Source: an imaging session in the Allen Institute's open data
# Motor cortex when water comes free: a neuron that never took control, and two neighbours that follow licking and drinking

One neuron in this mouse's motor cortex was connected to a water spout, so that its activity would pull the spout to the mouth. The spout arrived on 131 of 134 trials, which looks like mastery. Yet the neuron produced a clear burst on the way to only five of those arrivals. The connection was so sensitive that the flicker of measurement noise could do the work.

The session therefore shows what these cells do when reward asks almost nothing of them. The connected neuron grew no more active as the trials went on, and its largest bursts tended to come during licking, too late to earn anything. Two neighbours carried the most dependable signals. One rose just before the tongue touched the spout, wet or dry. The other responded far more strongly when water came. Both kept their opening response for half an hour, while their later activity shrank along with the mouse's drinking.

## The circuit and the task

The upper layers of motor cortex combine sensory and thalamic input with local recurrent activity, and feed the deeper neurons that send commands to the brainstem and spinal cord. A brain–computer interface gives one of these upper-layer cells a direct effect on the world. Other work with this task found that mice raise the activity of the chosen "conditioned" neuron within minutes, more than that of its neighbours, and that success rises by about 23% by the fortieth trial (*Functional reorganization of motor cortex connectivity during learning*, bioRxiv preprint, 2026).

Here a two-photon microscope followed 18 hand-picked cells about 125 micrometres deep in primary motor cortex, near the top of layer 2/3. The mouse was a head-fixed, four-month-old female whose earlier training is not documented. Her genotype, Dbh-Cre, gives genetic access to noradrenaline neurons, whose cell bodies lie in the brainstem. She had received virus near those neurons, so their axons may add to the background light in cortex. The recorded regions are the size of cell bodies, and I take them to be cortical neurons of unknown type. Activity is given as the percentage change in fluorescence from each cell's baseline. Eleven of the 18 showed almost no clear calcium transients, the brief brightenings that mark firing.

Seven minutes of rest preceded 35 minutes of task. Each trial began with the spout withdrawing and a tone sounding. The spout stepped forward whenever the conditioned neuron's fluorescence exceeded a threshold, and had 10 seconds to make the ten steps into reach. The mouse then had another 10 seconds to lick, which released the water. After a reward, the next trial waited until the neuron's signal had stayed low for half a second.

## Noise was enough to move the spout

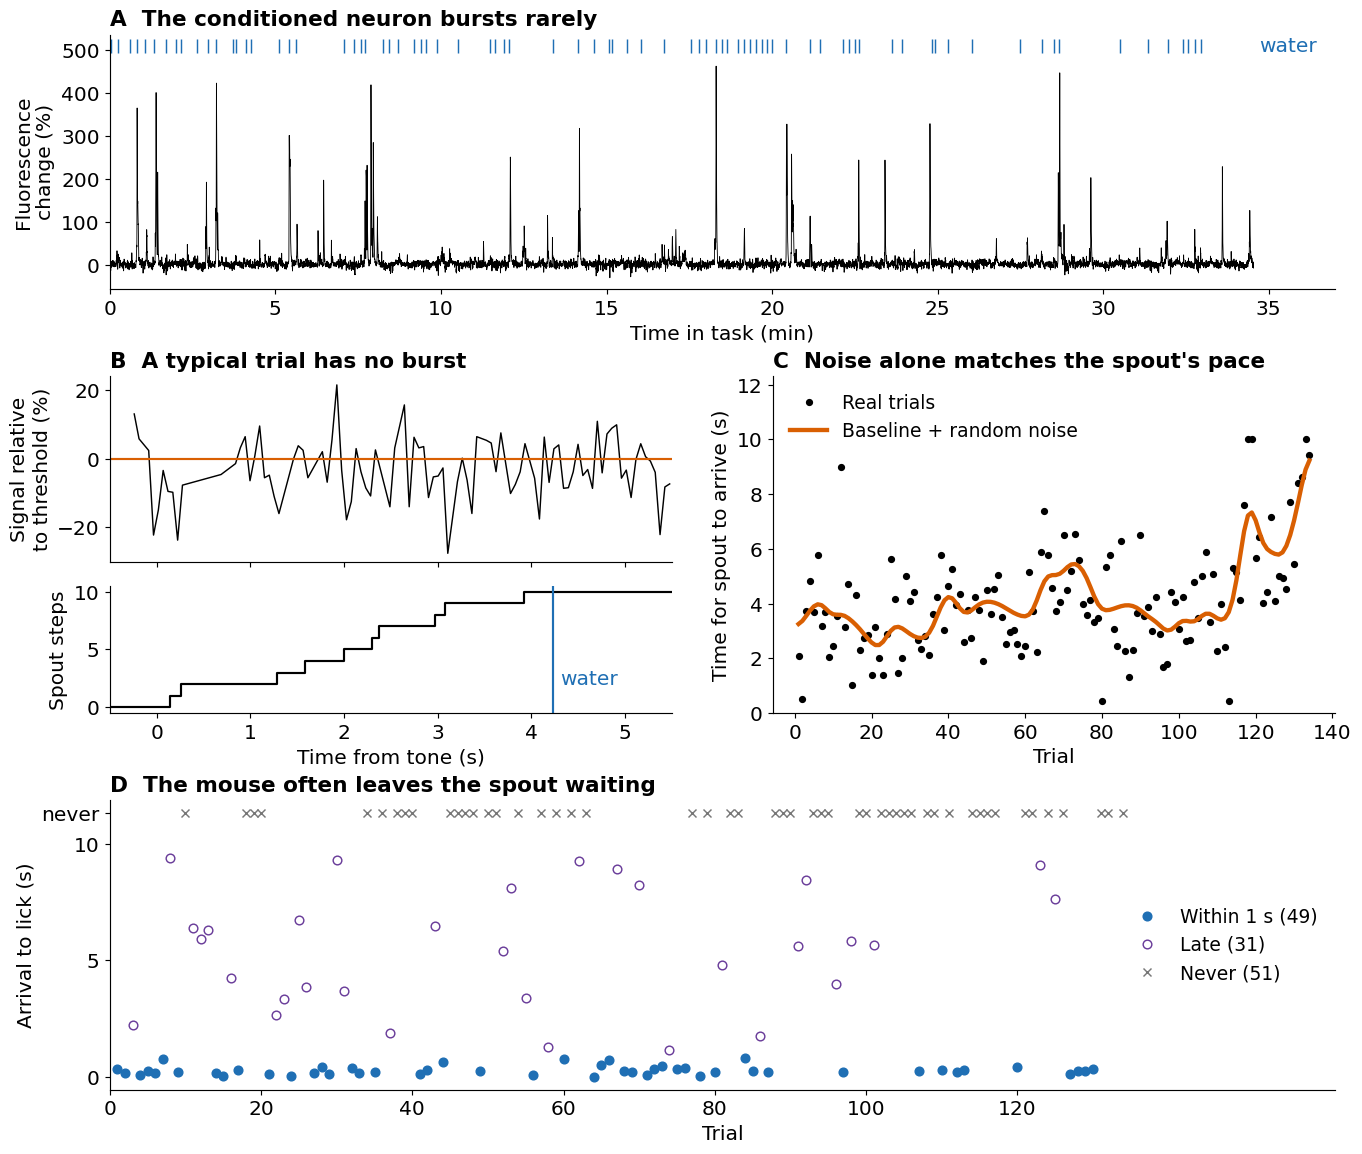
The conditioned neuron was nearly silent, with rare, large calcium transients that I will call bursts (panel A). It exceeded 50% above baseline 52 times, and spent only 3% of the task there. The median burst reached 127% and the largest 463%. Large bursts fell by half in about 0.55 seconds.

The threshold, however, sat within 2% of the neuron's typical level, while its signal jittered by 8% from one image to the next. That jitter was independent between cells, as expected of noise in counting photons. The conversion from brightness to speed was also 4.8 times steeper than the setting calculated from the rest period. Upward flickers moved the spout and downward flickers never moved it back, so it ratcheted forward (panel B). Even counting smaller events, down to 30% above baseline, the neuron was visibly active during only 11 of the 131 successful approaches.

Replaying signals through the spout's rule shows how little the neuron needed to do. Its real signal reproduced the trial-by-trial arrival times well (rank correlation 0.91). Its slow baseline plus random noise, with no bursts at all, delivered the spout on an average of 131 trials in a median of 3.8 seconds. The real figures were 131 trials and 3.9 seconds. Smoothing the jitter out of the real signal cut arrivals to 58. Single spikes may hide within that jitter, but they are not needed to explain the performance.

The spout slowed from 3.2 seconds in the first third of trials to 4.4 seconds in the last, and this too needs no neural explanation (panel C). All 18 cells faded, by 3–15%, probably through bleaching or a gradual optical change. The conditioned neuron lost 8% and sank below its fixed threshold. With that baseline taken into account, arrival time had no remaining trend across trials.

## The conditioned neuron burst during licking

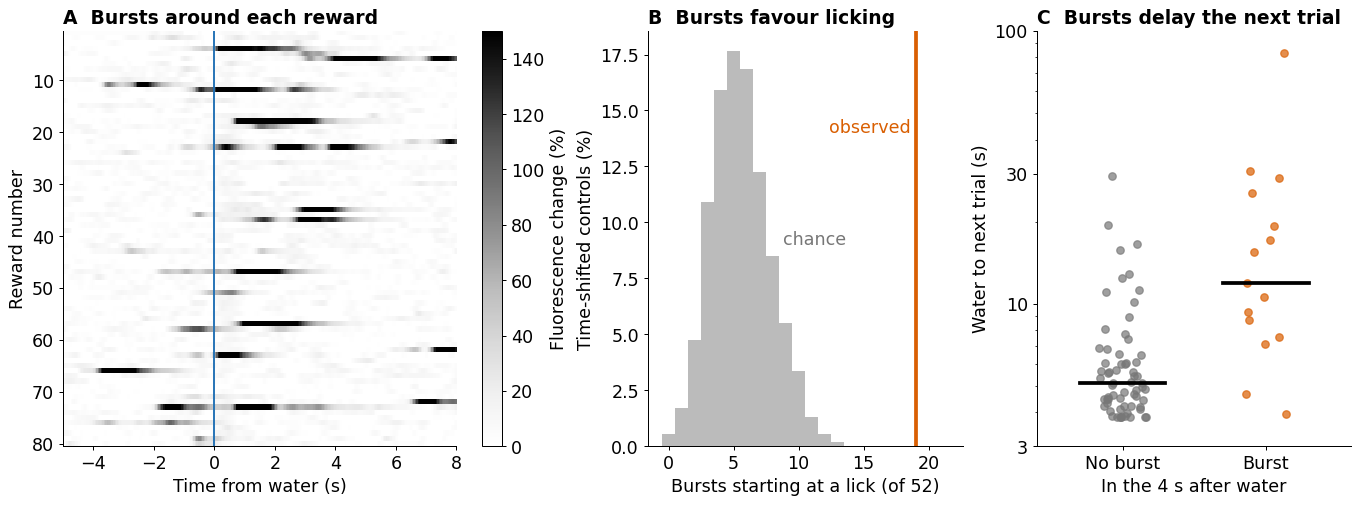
The conditioned neuron showed no sign of learning. It burst 1.0 times a minute at rest and 1.5 times a minute in the task, a difference within chance. Successive thirds of the session held 22, 16 and 14 bursts. The tone did not recruit it: six bursts began within two seconds of a tone, where chance predicts about seven.

Its bursts did cluster around licking. Nineteen of the 52 began within a quarter of a second of a lick, against 5.5 expected when the two records were shifted in time (p < 0.001; panel B). The excess held when each cluster of bursts was counted once. Bursts during licking were also larger, with a median of 232% against 102% for the others. In all, 22 task bursts outgrew the largest of the seven at rest, and summed burst activity per minute was three times higher in the task. More than three seconds from a lick, however, it was about the same as at rest.

The link was loose, though. Only 11 of 80 rewards were followed by a new burst within three seconds (panel A), and 21 bursts began more than three seconds from any lick. A plausible mechanism is that input related to mouth movement brings this cell closer to firing, and only occasionally carries it into a burst. Consistent with that, the neuron rose by about 5% at the start of drinking even on rewards without a burst. That small rise could also be light from surrounding nerve fibres.

This timing worked against the mouse. Because a new trial required a quiet neuron, a burst in the four seconds after water lengthened the median wait from 5.1 to 11.9 seconds (15 rewards with a burst, 65 without; panel C). The study cited above also found longer waits as conditioned neurons grew more active, but there the activity paid for itself in faster rewards. Here bursts could speed the spout, and four of the five approaches containing one took under two seconds. They seldom came at that moment, and water was on offer regardless. My guess is that the circuit had almost no difference in outcome to learn from. One session cannot show that this neuron would have learned under a stricter rule.

## The cells gave little warning of a missed drink

The mouse collected only 80 rewards, and 51 of her 54 failures happened with the spout already in place (first figure, panel D). Her behaviour took three forms. On 49 trials she licked within a second of arrival, typically after 0.23 seconds. On 31 she licked late, after a median of 5.7 seconds. On 51 she let the full 10 seconds pass. Ignored arrivals rose from 22% in the first third of trials to 38% in the second and 59% in the last.

Growing satiety is the natural explanation, but it was not a simple switch-off. She ignored the spout as early as the tenth trial and still made quick collections near the end.

In 86 trials free of earlier licking, the cells' joint activity before the tone did not predict a prompt collection in held-out trials (a score of 0.42, where 0.5 is chance and 1 is perfect). The best hint came in the last second or two of the approach, when the conditioned neuron was about 3% brighter before prompt collections (a score of about 0.7). Among 18 cells and several time windows, that could be chance. It might also reflect preparation to lick, or a livelier spout catching her attention. No video of her pupil or body was available to test arousal.

## One neuron follows licking, another follows drinking

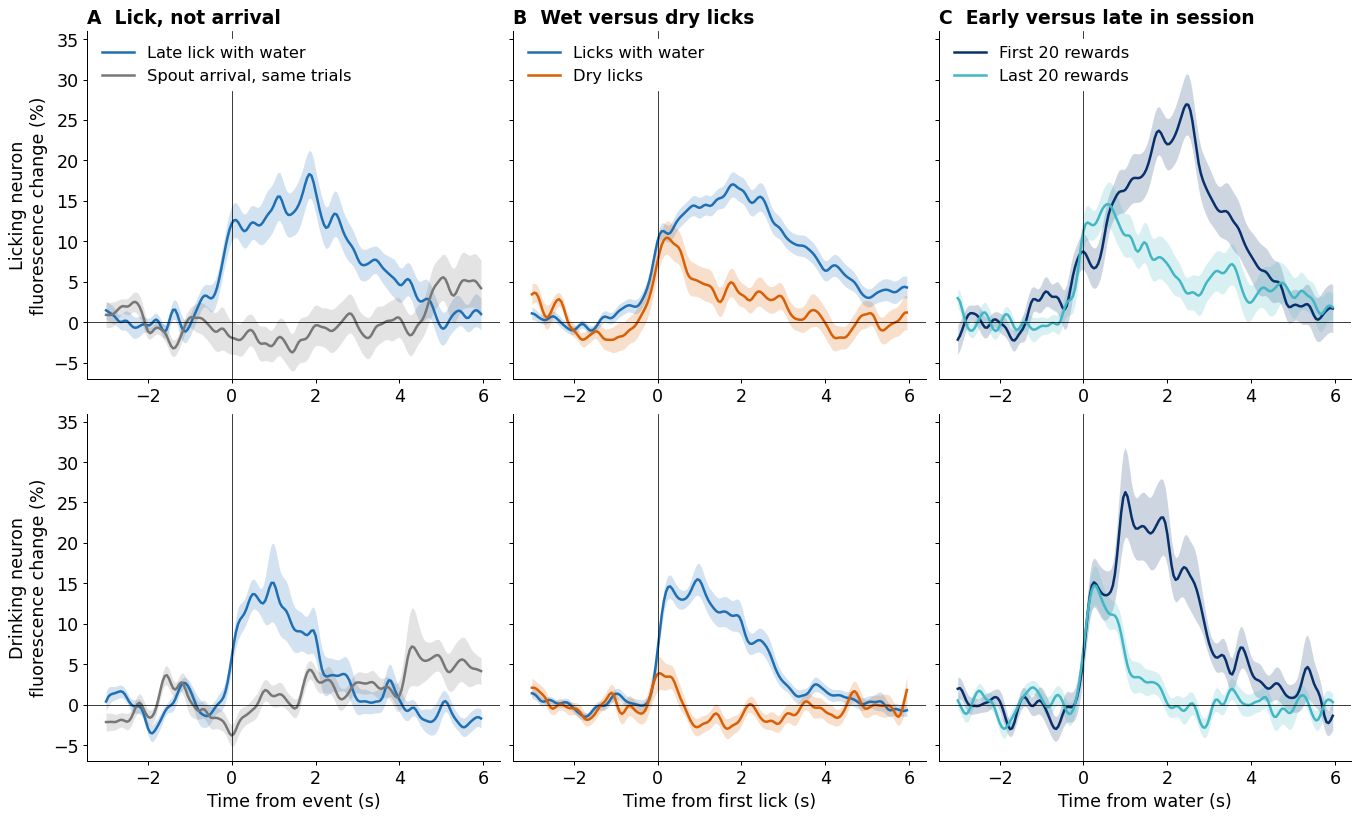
Besides the conditioned neuron, only two of the 18 cells brightened reliably at reward. I call them the licking neuron and the drinking neuron. They rose by 14% and 13% on average over the first two seconds, and were above their preceding level on 78 and 76 of the 80 rewards.

The mouse's hesitations separate the sight, sound and feel of an arriving spout from the act of drinking. On 25 trials she waited more than three seconds. Neither neuron responded to the arrival (−2% and 0%), and both responded fully when she finally licked (14% and 11%; panel A). On average neither responded on ignored trials, which suggests that most were true omissions and not licks the sensor missed.

The two cells differed in timing. The licking neuron reached half of its initial rise about 0.09 seconds before the tongue touched the spout, and the drinking neuron about 0.04 seconds after. The absolute times are uncertain by roughly a tenth of a second, but the order does not depend on that.

They differed more sharply over water (panel B). In 38 bouts of licking that released nothing, the licking neuron rose almost as steeply as in rewarded bouts, and averaged 8% over the first second against 13%. The drinking neuron gave only a brief, small rise and averaged 1%, against 14% with water. Dry bouts were much shorter, typically two licks in that second against seven. The gap remained among bouts with four to six licks, at 2% for eight dry bouts and 13% for 24 wet ones, although three of the eight drew a nearly full response.

The clearest test came on 15 trials when the mouse began licking before the spout had fully arrived. During those early dry licks the licking neuron was already up by 10%, while the drinking neuron stayed at baseline. Once the water came, the drinking neuron rose on all 15 trials, to an average of 20%.

Neurons that encode licking are known to be common in mouse motor cortex (*A stable, distributed code for cue value in mouse cortex during reward learning*, eLife, 2023). The licking neuron fits that class, and its early rise suggests a motor command or a copy of one. It was also active at times during rest, so it may follow a broader set of movements. The drinking neuron probably receives feedback from fluid in the mouth, or takes part in a tongue and jaw pattern used mainly for lapping. Its onset is fast enough that the click of the valve could contribute. Nothing here shows that it represents the value of reward.

Brain movement is an unlikely source of either response. Allowing for measured motion left the licking neuron's response at 11% and the drinking neuron's almost unchanged.

## The opening response lasts while the rest fades

The mouse drank ever more briefly. Between the first and last 20 rewards, her median lick bout shortened from 2.2 to 0.8 seconds, although the valve opened for the same time on every reward.

The two neurons shortened their responses with her (panel C). In the first half-second, the drinking neuron rose by 13% both early and late in the session. Between one and three seconds after water, its response collapsed from 19% to 1%. The licking neuron's opening response did not weaken either (7% early and 13% late, with no reliable trend), while its later response fell from 21% to 7%.

Fading fluorescence would have reduced both phases, so it cannot explain this. The later phase tracked the number of licks on each reward, with correlations of 0.68 for the drinking neuron and 0.65 for the licking neuron. These stayed at 0.46 and 0.48 after allowing for time in the session. The drinking neuron also showed a modest decline beyond what lick count explained (correlation with time −0.31), leaving room for a direct effect of satiety.

My guess is that falling thirst ends each bout sooner through circuits elsewhere, while these cortical cells report each bout for as long as it lasts. An average over several seconds would have suggested a weakening reward signal. A similar caution comes from rat prefrontal cortex, where reward-related activity has been traced to consumption (*Reward-related activity in the medial prefrontal cortex is driven by consumption*, Frontiers in Neuroscience, 2013).

## What the other cells share is partly mechanical

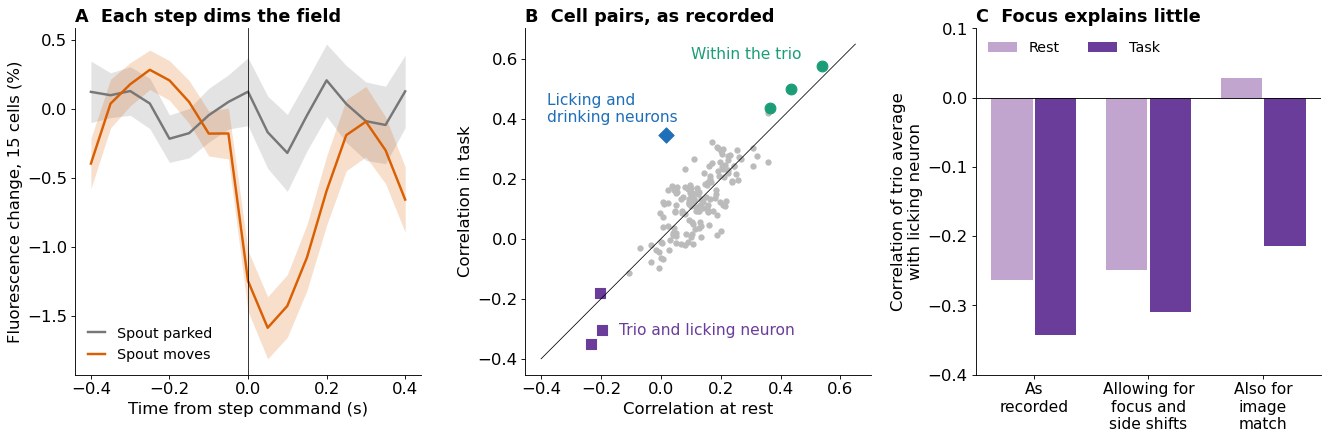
On ignored trials, the remaining 15 cells were 2% dimmer while the spout approached than while it stood still. This could be read as inhibition of bystanders while the conditioned neuron works.

The details point to a mechanical cause. Each step of the spout dimmed these cells by 1.3% almost at once, and they recovered within a quarter of a second, faster than the conditioned neuron's calcium signal decayed (panel A). The same commands sent to a parked spout changed them by only 0.1%. The match between the live image and a reference picture also worsened during the approach on all 51 ignored trials, by a median of 25%. Probably the stepping motor shook the preparation or the mouse flinched, although the spout's single long withdrawal caused no dimming while it lasted.

Nine of these cells also dimmed by 2–5% at the start of drinking. That could be real inhibition, and most of it survived correction for measured motion. But licking moved the brain too, and motion was sampled only about once a second for most of the task. I leave this dimming unresolved.

Correlations between cells need the same care. Second-by-second fluorescence was weakly correlated, averaging 0.12 both at rest and in the task, and the pattern across all 153 pairs was well preserved between the two (0.81; panel B). One trio of cells rose and fell together, with correlations of 0.45–0.58 in the task. Their average ran opposite to the licking neuron (−0.26 at rest and −0.34 in the task), as a competing assembly would.

Yet none of the trio produced a single clear transient in the task. Measured shifts in focus and position explained little of the opposition (panel C). Instead, whenever the image match worsened, the trio tended to dim and the licking neuron to brighten, and allowing for that erased the opposition at rest (0.03) and weakened it in the task (−0.21). My reading is that the mouse's movements dim the trio optically while really exciting the licking neuron. Competition between the cells is unsupported here, though not disproved.

The licking and drinking neurons were uncorrelated at rest (0.03) and during task periods without licking (−0.01), but reached 0.34 over the whole task. Their shared tie to drinking is enough to explain this: with lick count and time allowed for, the sizes of their responses barely varied together (0.12). The conditioned neuron's correlation with the other cells averaged only 0.02.

## What this session adds

In this one mouse, the dependable signals in a small patch of upper motor cortex concerned the mouth. One cell announced the lick, another distinguished wet licks from dry, and a third, nominally in charge of the spout, burst most strongly while the tongue was already at work. Each description rests on a single hand-picked cell, so none tells us how common its kind is.

Other work shows that this circuit can reshape a single neuron's activity within minutes. Here 80 rewards, delivered almost regardless of that neuron's bursts, left no such change. That fits the idea that cortex strengthens activity only when the activity makes a difference to the outcome, although waning thirst could equally have held learning back.

